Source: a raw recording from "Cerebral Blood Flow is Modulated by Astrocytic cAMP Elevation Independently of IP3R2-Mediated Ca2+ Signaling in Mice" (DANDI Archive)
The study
Astrocytes wrap the brain's blood vessels. The authors ask whether a rise in astrocyte cAMP changes vessel diameter, and whether this needs calcium release through the IP3 receptor type 2. In test mice, astrocytes carry bPAC, a bacterial enzyme that makes cAMP under blue light.

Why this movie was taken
It is one of many recordings, from the comparison group for the bPAC mice, and was not chosen for what it shows. A female C57BL/6j control mouse, 10 weeks old, under ketamine-xylazine, is filmed from above over somatosensory cortex with a one-photon macroscope. Left: fluorescence of a red calcium indicator in astrocytes (brighter when calcium rises); vessels are dark and single cells are not resolved. Right: smoothed change from the first 14 s, from -20% (black) to +20% (white), mid-grey meaning none. Blue light is on from 14.2 to 17.2 s; an even flash then is light leaking into the camera. The clip is an excerpt, 0 to 89.4 s, about 0.6 s per frame, each averaging three raw frames. Blood volume, movement and bleaching also alter brightness; motion and bleaching are uncorrected. The scale is not recorded.

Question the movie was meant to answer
In a control mouse, does astrocyte calcium fluorescence or the appearance of the vessels change after a blue-light pulse, and if so when and where?

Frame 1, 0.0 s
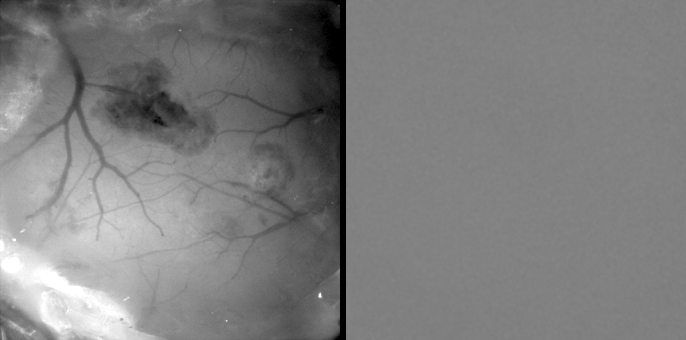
The tissue is living somatosensory cortex, where astrocytes fill the space between neurons and press their endfeet against the vessels. Astrocytes release calcium from the endoplasmic reticulum, largely through IP3 receptor type 2, and their signals may influence the smooth muscle that sets arteriole diameter. Here the astrocytes' calcium indicator gives a diffuse glow, summed over many cells and depths. Haemoglobin absorbs light, so branching surface vessels stand out as dark trees that taper into the cortex from opposite sides; arteries and veins cannot be told apart with confidence.

In test mice, blue light drives bPAC to make cAMP. This comparison mouse should lack that light-driven cAMP rise, so the pulse asks what light alone does to astrocyte calcium or vessels.

Before the pulse, the astrocytes sit at their resting calcium level: the change map is almost uniformly mid-grey, with no local rise and no vessel-shaped pattern. Ketamine-xylazine probably contributes to this quiet, since anaesthesia suppresses astrocyte calcium signals in other studies. A dark, irregular patch beside a large vessel is probably blood near the surface, and a smaller ring-shaped patch may be another disturbed site, perhaps from surgery or injection. Fluorescence there will be harder to read as calcium.

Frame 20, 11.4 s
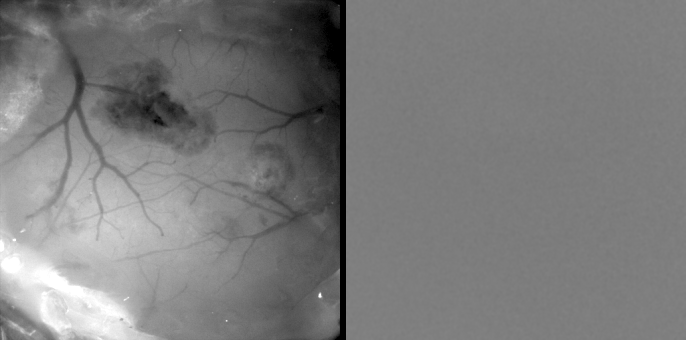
The astrocytes stay at rest through nearly the whole baseline: no patch of cortex brightens and no calcium wave spreads across the 11 s. The surface vessels keep their branching and apparent width, so no dilation or constriction is visible at this scale. Small, brief calcium events in single processes or endfeet could still occur and be averaged away, because each point sums many cells.

The cortex does lose a little fluorescence, nearly 1% over central cortex since the start, most of it after about 8 s, and about 0.3% at the margins, without following the vessels. A loss that is greatest where the indicator glows most fits slow bleaching; a small, widespread rise in blood volume or a gentle fall in astrocyte calcium cannot be excluded. Because this drift began before any blue light, a similar slow decline after the pulse should not by itself be credited to the light. A real response would have to depart from this trend, or show a local or vessel-shaped pattern.

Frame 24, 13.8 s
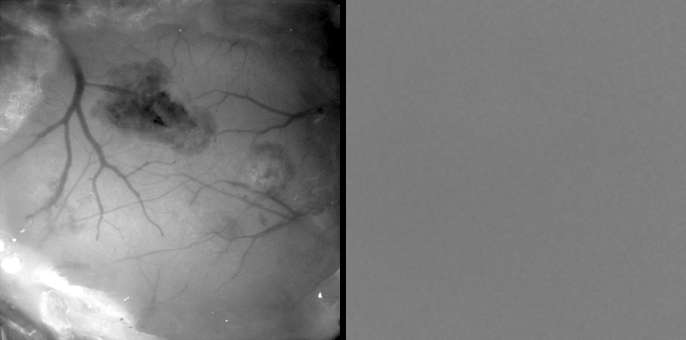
The astrocytes are still at rest in the last moments before the blue light: no patch of cortex gains or loses indicator fluorescence on its own, and the surface vessels keep their branching and apparent width. The baseline therefore closes with no spontaneous calcium wave or visible vessel movement under way that could later be mistaken for a response to the pulse.

Two kinds of brightness change now overlap. The field lightens and dims by a few tenths of a percent from frame to frame, almost equally over cortex and margins, probably from flicker in the excitation light or small blood-volume changes with breathing and heartbeat. Beneath it lies the slow loss, about 1% over central cortex since the start but only about a third as much at the margins. That uneven pattern separates the loss from the flicker and fits bleaching of the indicator. An even change of a few tenths of a percent after the pulse would lie within the flicker, and a slow loss centred on the cortex would continue a trend already present.

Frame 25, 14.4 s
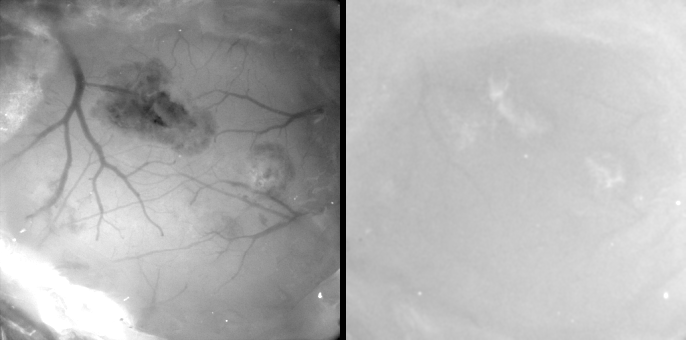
The blue light has just come on, and the astrocytes show no calcium response that can be separated from it. Fluorescence jumps by roughly a tenth across the field within one frame, including non-cortical margins; astrocyte calcium waves usually take seconds to spread, so leaked light is the likeliest source. Blue light can also brighten some red calcium indicators without any calcium change, which would matter if brightness lingered after the pulse.

The strongest relative gains lie in the presumed blood patch, the ring-shaped site and tiny surface specks. These places probably reflect blue light, and added light makes a larger percentage where the tissue was dark, so they need not mark active astrocytes. The large vessel and some branches brighten slightly less than the cortex around them, probably because haemoglobin absorbs blue light strongly. Their apparent width is unchanged, so this vessel-shaped pattern is not evidence of dilation or constriction.

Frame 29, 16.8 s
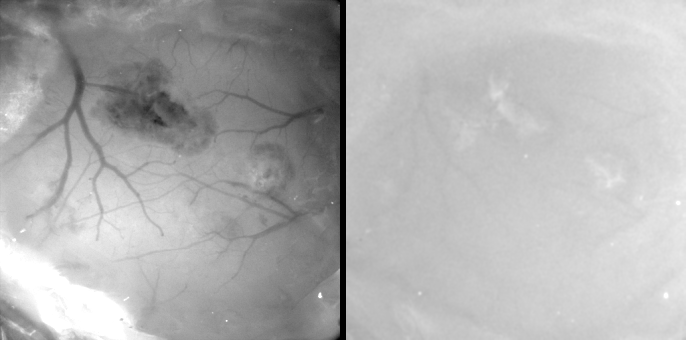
The astrocytes show no spreading calcium response during the blue-light pulse, but their indicator adds a small gain of its own to the leaked light. Fluorescence over central cortex climbs by about 0.6% between the first and second lit frames, while the margins barely change; it then holds level to 16.8 s. There is no travelling front and no new active patch. Leaked light alone should be as steady over cortex as at the margins, so the extra gain must come from the indicator or the tissue. Blue light brightens some red calcium indicators without any calcium change (PMC4846379), and such a rapid rise to a plateau fits that; a small, uniform calcium rise would look the same.

The branches of the large vessel stay darker than the surrounding cortex in the change map from the first lit frame, slightly more so by 16.2 and 16.8 s, and keep their apparent width. Strong absorption of blue light by haemoglobin, with the added glow of the cortex around them, explains this better than a vascular response. What remains once the light goes off will be more telling.

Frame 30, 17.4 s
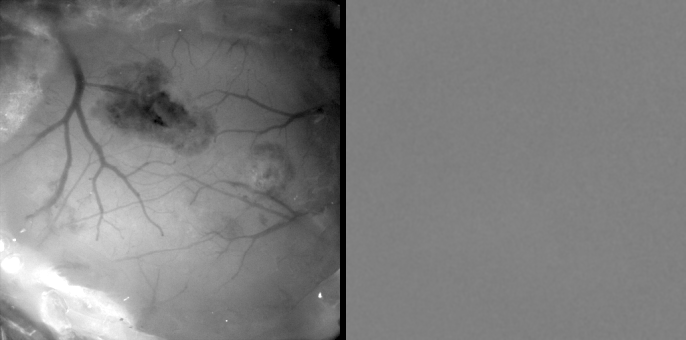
The astrocytes' indicator keeps a trace of extra fluorescence in the first frame after the blue light. The whole field drops by roughly a tenth within one frame, which is the leaked light going out, but central cortex remains about 0.9% above its level just before the pulse while the margins are nearly back. This residue has the same cortex-centred pattern as the small gain during the pulse and lacks the bright patch and ring of the leak, so leftover blue light does not explain it. Transient brightening of the red indicator by blue light, known to occur without calcium (PMC4846379), is the likeliest cause. A small, diffuse calcium rise cannot be excluded, although astrocyte calcium usually takes seconds to be pumped back into stores.

The presumed blood patch, the ring-shaped site and the vessel branches have lost nearly all their contrast in the map, so that pattern belonged mainly to blue light over absorbing blood. The vessels keep their apparent width, but a slower calcium or vascular response could still develop over the coming seconds.

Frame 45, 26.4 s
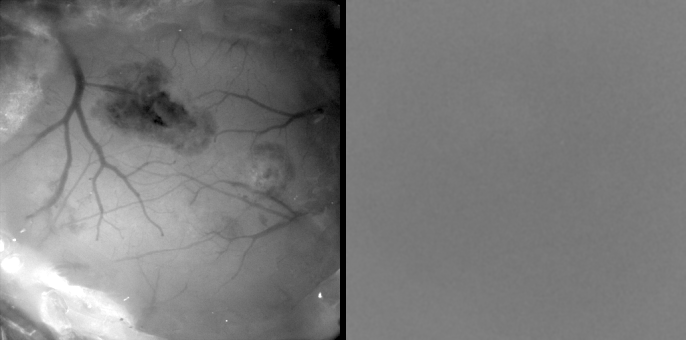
The astrocytes do not mount a delayed calcium rise in the 9 s after the pulse. The small extra glow left at 17.4 s is gone by about 18.6 s, which suits an indicator relaxing after blue light better than slow astrocyte calcium. Their fluorescence then sinks to a little over 1% below baseline over central cortex by 26.4 s. The dip is broad and shallower toward the margins, with no travelling front.

This decline has the same cortex-centred pattern as the loss before the pulse and runs at a broadly similar pace, so it is not clearly a response to the light. Bleaching fits. More blood in vessels too small to resolve could contribute, since haemoglobin absorbs the fluorescence: blue light alone dilates cortical arterioles in mice without any opsin, including under ketamine-xylazine (PMC5290324). A slight fall in astrocyte calcium would look the same.

The surface vessels keep their apparent width and leave no outline in the map, so resolved dilation is not seen. Recovery would argue against bleaching; continued decline would leave it open.

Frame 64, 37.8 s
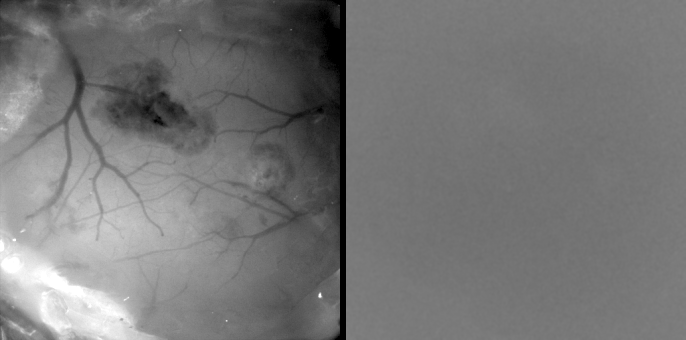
The astrocytes still show no delayed calcium rise by about 20 s after the pulse. Their indicator fluorescence sinks further, from a little over 1% to roughly 2% below baseline over central cortex, a loss now several times the frame-to-frame flicker. The decline is not smooth: it eases slightly around 34 s and is a little deeper at 36-37.8 s. It remains broad and deeper over central cortex than at the margins, with no front or active patch.

The lack of recovery makes a brief light-evoked rise in blood volume less likely, since such responses in other work usually peak and fade within seconds to tens of seconds. Bleaching fits better, and the deeper centre does not argue against it, because stronger excitation and more indicator there would make the loss larger. A slow drift in blood volume or a small, lasting fall in astrocyte calcium remains possible.

The surface vessels keep their apparent width and position and leave no outline in the map, so no resolved dilation or constriction has followed the light. A very faint dark line at the tissue margin near the root of the large vessel follows no vessel and probably marks a slight local shift of that edge.

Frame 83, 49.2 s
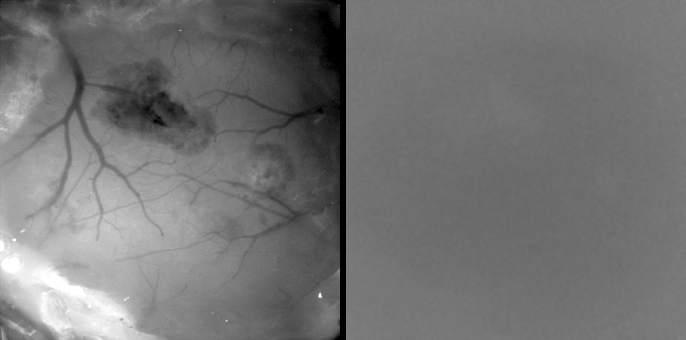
The astrocytes still show no calcium rise 32 s after the pulse. Their indicator fluorescence has slipped further, to roughly 2.5-3% below baseline over central cortex. It eased briefly near 41 s, then stayed lower from 43 s on. At this pace about 1% would have been lost during the whole baseline, close to what central cortex did lose then, so the decline did not start with the blue light.

The presumed blood patch and, more faintly, the ring-shaped site are slightly lighter than the cortex around them, meaning they have lost less. They are not active astrocytes: neither rises above baseline. Probably less of their light comes from indicator, and blood shields what lies beneath. That pattern, with smaller losses at the margins, argues against simple lamp dimming and fits bleaching, though slowly rising blood volume or falling astrocyte calcium in healthy cortex could look alike.

The surface vessels keep their apparent width and leave no outline in the map.

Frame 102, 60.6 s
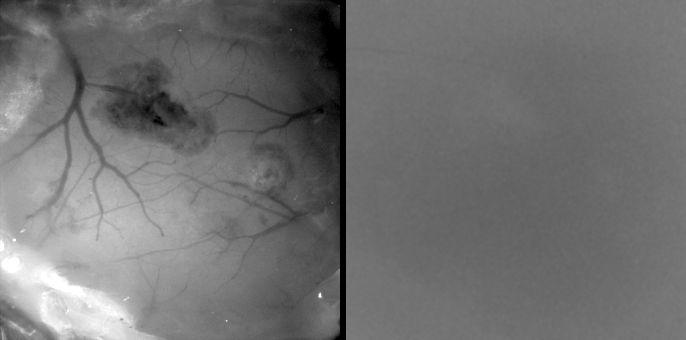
The astrocytes still show no calcium rise 43 s after the pulse; their indicator fluorescence has only kept slipping, to roughly 3.5-4% below baseline over central cortex. The loss deepens by about 1% over this interval, nearly all of it by about 55 s, with a small, brief rebound near 57.6 s. With no lasting recovery for over 30 s, a brief light-evoked blood-volume response becomes less likely still. Bleaching remains the best fit, though a slow rise in blood volume or fall in resting calcium cannot be excluded without a recording lacking the pulse.

The presumed blood patch again loses less than its surroundings, and so, by about 0.2%, does the ring-shaped site. Both keep this contrast steadily, as expected where less of the light comes from healthy, labelled astrocytes. The thin dark line near the root of the large vessel, along the tissue margin, becomes clearer from about 58 s and probably reflects a slight local shift of that edge, since the vessels themselves do not move. The surface vessels keep their apparent width, so no resolved dilation or constriction has appeared.

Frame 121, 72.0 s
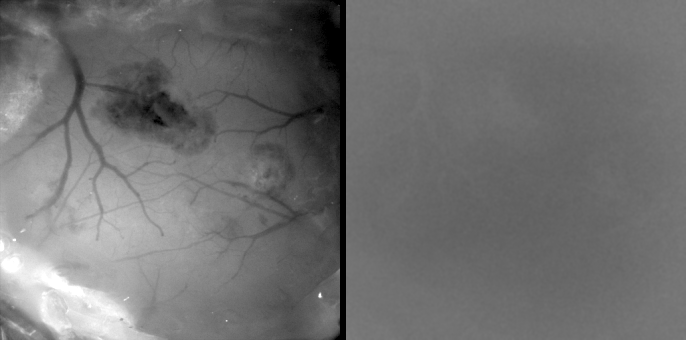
A brief vascular event passes through the cortex about 50 s after the pulse, without a resolved astrocyte calcium wave. At 67.2 s thin, pale surface vessels lighten first; one frame later, at 67.8 s, the large dark tree and the tree on the opposite side lighten too, by roughly 0.2-0.4% relative to the cortex around them. Central cortex brightens by about 1.2% between 66.6 and 67.8 s, more than the flicker, and the gain is gone by about 70.8 s. The pale vessels fade with it, while the dark trees stay slightly lighter than before through 72.0 s.

Less haemoglobin in the light path would lighten vessels and cortex together. The pale vessels may be arteries and the darker trees veins, so a short dip in blood content, perhaps from a deep breath, a pressure change or brief arteriolar narrowing, is a reasonable guess. The large tree changes width by no more than about 1-2% and the vessels do not move, which argues against tissue movement; a focus change is less likely because it should not lighten one set of vessels before the other. Coming once and so late, the event cannot be credited to the blue light.

Otherwise the indicator stays roughly 4-4.5% below baseline over central cortex, the same slow loss as before.

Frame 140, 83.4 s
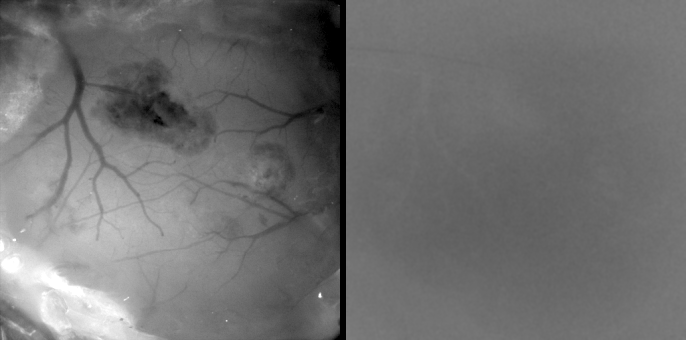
The astrocytes still show no calcium rise 66 s after the pulse. Their indicator fluorescence stays roughly 4-4.5% below baseline over central cortex; any further loss since 72 s is well under 1% and cannot be separated from flicker. The presumed blood patch continues to lose less than the cortex around it. A slow, broad loss without recovery still fits bleaching best, but does not rule out a lasting small change in blood volume or resting calcium.

The large vessel tree has not returned to its earlier state after the event near 68 s. It stays about 0.2-0.4% lighter relative to the cortex around it, waxing and waning without disappearing, and the opposite tree remains faintly lighter too. The thin pale vessels lighten weakly again near 76 and 80 s, when the large tree fades. A small, lasting fall in blood content with slow fluctuations could do this; a slight focus drift is harder to exclude for the lasting part. The dark line at the tissue margin strengthens near 80 s and follows a different course, so it probably has a separate cause, a small local shift of that edge. The vessels keep their position, branching and apparent width, so no resolved late dilation or constriction has appeared.

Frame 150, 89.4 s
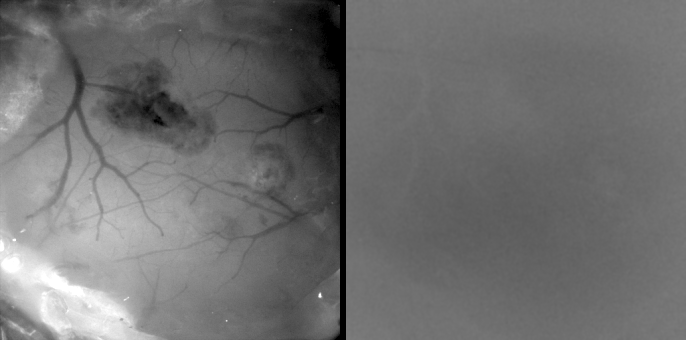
The astrocytes end the clip without a delayed calcium rise, 72 s after the pulse. Their indicator fluorescence ends roughly 4-5% below baseline over central cortex, with late changes little larger than flicker. In this control mouse, the clear changes tied to the blue light were the leaked-light flash and a cortical glow of about 1% that outlasted it by only a second. The slow, broad loss fits bleaching best, partly because it had begun before the pulse, though only a recording without the pulse could exclude a small lasting shift in blood volume or resting calcium. Averaging over many cells would also hide weak endfoot signals.

The large vessel tree weakens in the map near 85-86 s, as the thin pale vessels briefly lighten, and is again clear at 88-89.4 s, while its apparent width holds. This exchange between the two sets of vessels recurs about every 5 s and could be small, slow changes in blood content or tone; that is a guess from a faint signal. The dark line at the tissue margin stays present and does not follow the tree, so a separate shift of that edge explains it better. Nothing here is timed to the blue light.

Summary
Astrocytes fill the cortex and press endfeet against its vessels. Calcium released from their internal stores, largely through IP3 receptor type 2, may influence arteriole muscle. Here their indicator reports calcium summed over many cells, while haemoglobin makes surface vessels dark. This control mouse should lack the light-driven cAMP rise.

From 0 to 13.8 s the astrocytes rested, with no wave or local event; central cortex lost about 1%, more than the margins. At 14.4 s, fluorescence jumped by roughly a tenth everywhere and fell within one frame by 17.4 s, as leaked light should. On top of that, central cortex gained about 0.6% during the pulse, was still about 0.9% above its pre-pulse level at 17.4 s and lost the excess by about 18.6 s. Calcium-independent brightening of the red indicator by blue light (PMC4846379) is the likeliest cause. Fluorescence over central cortex then sank to about 1% below baseline by 26.4 s, 3.5-4% by 60.6 s and 4-5% by 89.4 s, without lasting recovery. Bleaching fits best. At 67.2-70.8 s the cortex brightened briefly by about 1.2% and the surface vessels lightened, thin pale ones first; the large tree then stayed faintly lighter to the end. The vessels kept their position, branching and apparent width.

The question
I saw no large, spreading or delayed astrocyte calcium rise after the blue light, and no resolved vessel dilation or constriction. The movie answers this partly. The only light-timed changes were the leak and the brief, cortex-centred gain of under 1% (15.0-18.0 s). Two other control mice given the same 3 s pulse showed a similar gain, and it was not clear after 1 s pulses in two other control recordings; a small calcium rise cannot be fully excluded. Weak endfoot signals would be averaged away. The slow, broad fall began before the pulse with the same pattern, so the light need not have caused it, but a small loss of calcium or gain in blood volume could add to it. The vessel event at 67 s came 50 s after the pulse, once, and cannot be credited to the light.

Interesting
1. At 67.2 s thin pale vessels lightened, and about 0.6 s later both dark trees did, as the cortex brightened. If the first are arteries and the second veins, a brief dip in blood content passed through the bed, perhaps from a deep breath, a pressure change or arteriolar narrowing. Confidence is moderate that it is vascular, since the vessels did not move, and low for the cause. Breathing and blood-pressure records, haemoglobin reflectance imaging and two-photon diameter measurements would test it.

2. The red indicator's brief glow after a 3 s blue pulse could be mistaken for a small calcium response in bPAC mice. Photoswitching is likely (moderate confidence). A calcium-insensitive mutant of the indicator, or a red indicator that does not photoswitch, would separate it from calcium.

3. Cortical fluorescence fell most centrally and less over the presumed blood patch and the ring-shaped site. Bleaching is likely (moderate confidence), but rising blood volume or falling resting calcium could contribute. Trials without the pulse, at several excitation powers, alongside a calcium-insensitive fluorophore and haemoglobin imaging, would separate them.

